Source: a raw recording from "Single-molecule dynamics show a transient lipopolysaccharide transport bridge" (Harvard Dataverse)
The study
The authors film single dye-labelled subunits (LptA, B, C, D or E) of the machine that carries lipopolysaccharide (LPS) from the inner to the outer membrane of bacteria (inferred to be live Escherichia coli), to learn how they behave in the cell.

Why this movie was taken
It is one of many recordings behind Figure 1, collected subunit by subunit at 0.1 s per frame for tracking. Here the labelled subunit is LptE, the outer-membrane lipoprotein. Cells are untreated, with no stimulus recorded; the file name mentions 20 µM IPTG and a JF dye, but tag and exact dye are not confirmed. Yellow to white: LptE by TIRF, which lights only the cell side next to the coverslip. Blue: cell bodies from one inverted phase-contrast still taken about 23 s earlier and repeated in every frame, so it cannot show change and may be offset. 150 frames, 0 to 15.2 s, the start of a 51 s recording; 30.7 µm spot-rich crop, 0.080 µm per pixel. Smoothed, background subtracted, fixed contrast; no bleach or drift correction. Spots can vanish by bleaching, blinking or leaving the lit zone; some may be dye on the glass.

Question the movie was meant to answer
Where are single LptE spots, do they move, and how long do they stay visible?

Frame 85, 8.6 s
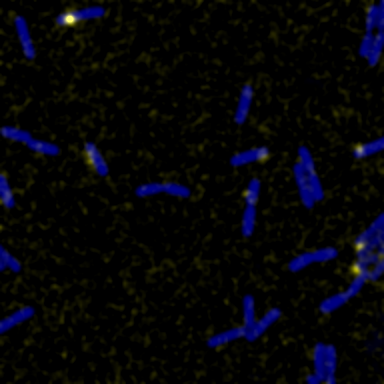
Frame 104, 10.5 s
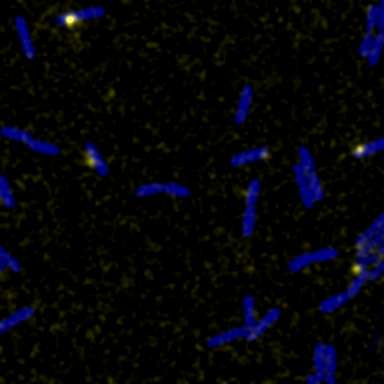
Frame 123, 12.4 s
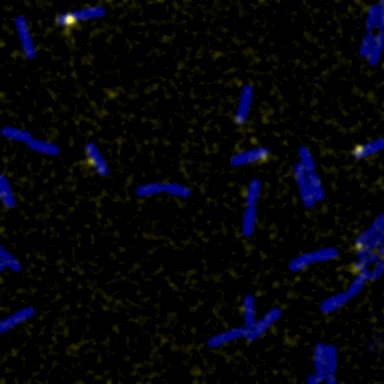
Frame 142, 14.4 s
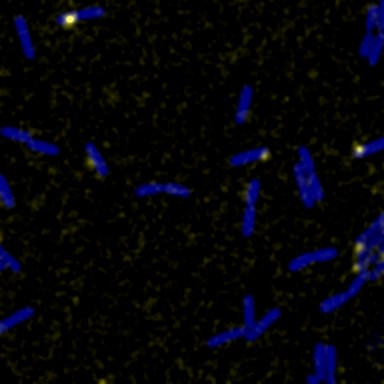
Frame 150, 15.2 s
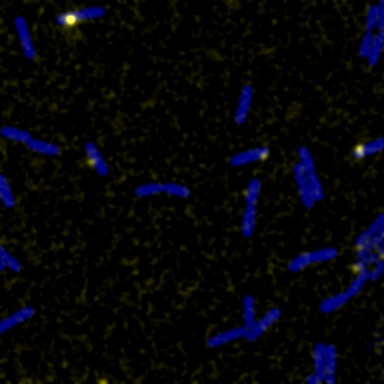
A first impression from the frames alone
One dim LptE signal leaves a pole and wanders inside the cell while all others stay fixed. Seen: a dim signal sits at the pole from about 12.1 s, lies inward along the rod by about 13 s and stays in that region until about 14.8 s. The notes estimate 0.02 to 0.04 µm²/s from this one track, far above the fixed sites. Known: LptE is a lipoprotein that is inserted in the inner membrane before the Lol pathway carries it to the outer membrane, and LptE seated in LptD should hardly move. Inference: this could be LptE without an LptD partner, perhaps more likely if the 20 µM IPTG induces extra LptE, or LptE still in the inner membrane before Lol transfer. The speed looks like a membrane protein rather than a free periplasmic one. It is the only candidate here for a second LptE population.

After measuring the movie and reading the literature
One faint LptE spot shifts inside its cell
In one bacterium, one of 13 tracked dots of the outer-membrane protein LptE shifts about half a micrometre inward from the cell's end during the 2.6 s it is visible, while the other 12 stay within 0.3 micrometre; why it moves is not known.

What would decide the biology comes first: LptD depletion, a Lol block, an IPTG series, the full 51 s recording and a cell-position marker are all needed and none can be run here. The cause is therefore untested.

What is seen is modest. Of 13 in-cell LptE tracks long enough to judge, one shifts by at least 0.3 µm. It appears at a pole at frame 120, lies about 0.45 µm further in from frame 128 and fades by 146. Fixed spots of equal brightness never shift so far: 0 of 600, and 0 of 400 when the split is free. The main rival, two fixed molecules lit in turn, fails on the in-between frames: 0 of 400 abrupt and 0 of 400 overlapping exchanges reach the observed score, although 1.6-3.2% of step surrogates from brighter real spots do.

How it moved is not settled. I first read a quick move followed by a hold, and rechecking went against that. Plain diffusion at 0.04 µm²/s matches every statistic tested (P 0.095-0.71), while a move-then-hold matches the scatter before and after in only 2-6% of simulations. Real fixed dim spots scatter as much as the late phase, so a hold is not excluded either. The first reader's 'wanders' and 0.02-0.04 µm²/s are thus allowed, but rest on one faint 2.6 s track chosen because it moved.

Such motion is uncommon for LptE. The tracker flags 10 of 97 in-cell tracks over four LptE movies, most of them weak or crowded; one, in other2, is clear, but it doubles in brightness as it moves. LptC gives 199 of 326 and LptA 18 of 53. One of 7 off-cell tracks here also moved, which keeps loose dye open. Cell rocking is open too, as the cell image is one earlier still.

The likeliest cause is one LptE diffusing slowly in an envelope membrane, about 60%. The nearest work I opened finds a lipid-anchored outer-membrane reporter at 0.021 µm²/s and wall-bound Pal at 0.004 (PMC7066135), so a mobile lipoprotein is of a known kind. Missing LptD partner or pre-Lol LptE remain guesses. Another file name includes 'MGdE', which may mean an lptE deletion complemented by induced LptE; 'extra' LptE would then be the wrong picture, but that is an inference from a name.

The source paper could not be opened, and its Figure 1 probably pools such tracks (inferred from the record). This is a real single event of low reach.

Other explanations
1) Two fixed LptE sites lit in turn, about 10%. For: the two-site step gives most of the fit gain and alone reproduces shift and MSD. Against: in-between positions; 0/400 step and 0/400 overlap, though 1.6-3.2% of step surrogates from brighter spots pass.
2) Cell rocking or sliding with a fixed LptE, about 12%. For: the cell picture is one earlier still and this rod has no second marker. Against: other spots do not drift. Not testable here: cell excess too faint.
3) Loose dye or label not on LptE, about 15%. For: off-cell spots exist and 1 of 7 off-cell tracks moves 0.32 µm. Against: it stays on the rod. No tag-free control.
4) Noise of a fixed dim spot, under 2% (0/600; 0/400).
5) Inner-membrane or free periplasmic LptE: included in the 60% and not separable. Inner-membrane LptC (199/326) and periplasmic LptA (18/53) do move in this assay, so mobility alone does not identify the membrane.

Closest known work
Nearest opened: PMC7066135 (passages). Outer-membrane lipoprotein tracking in E. coli: Pal median D_app about 0.004 µm²/s, lipoylated PAmCherry without the wall-binding domain 0.021. Same: a lipid-anchored outer-membrane protein moves slowly when not held. Differs: Pal, not LptE; tens of thousands of tracks; held by cell wall. Left as new: only that one LptE spot can move in this way, and even that may be in the unread source paper.
PMC11912417 (passages): LPS and OmpF immobile by FRAP, LptD clustered. Same: fits mostly still spots. Differs: no LptE tracking.
PMC5147803 (passages): FepA and TonB confined to radii 0.18 and 0.27 µm. Same: envelope proteins move locally. Differs: other proteins.
PMC10842706 (source): not readable.

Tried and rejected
Fixed spot plus noise: rejected. Two fixed spots in turn: disfavoured. My first claim that constant diffusion is excluded was wrong: a check used a signed shift and stopped at D=0.04; with absolute shifts D=0.04 fits, as does 0.06 (P 0.175-0.87). D=0.005-0.01 is too slow, 0.02 is marginal (P=0.01 for the shift), and 0.1 gives too much late scatter. My first claim of a measured 'hold' was withdrawn. Counting all ten LptE tracker hits as motion: rejected. Stage drift: rejected. Cell rocking: not testable.
PROCESSING: the movie is smoothed, enlarged twofold, clipped at zero (52% zeros) and cropped to 15 of 51 s. Smoothing correlates noise but the simulations used the same processed background, so it should not create the shift. Clipping may distort dim positions slightly, and added shot noise was not simulated, which may make simulated holds too quiet. TIRF projection shortens motion round the cell side. The excerpt ends soon after the event and cannot show recurrence. No frame averaging was applied in the file.

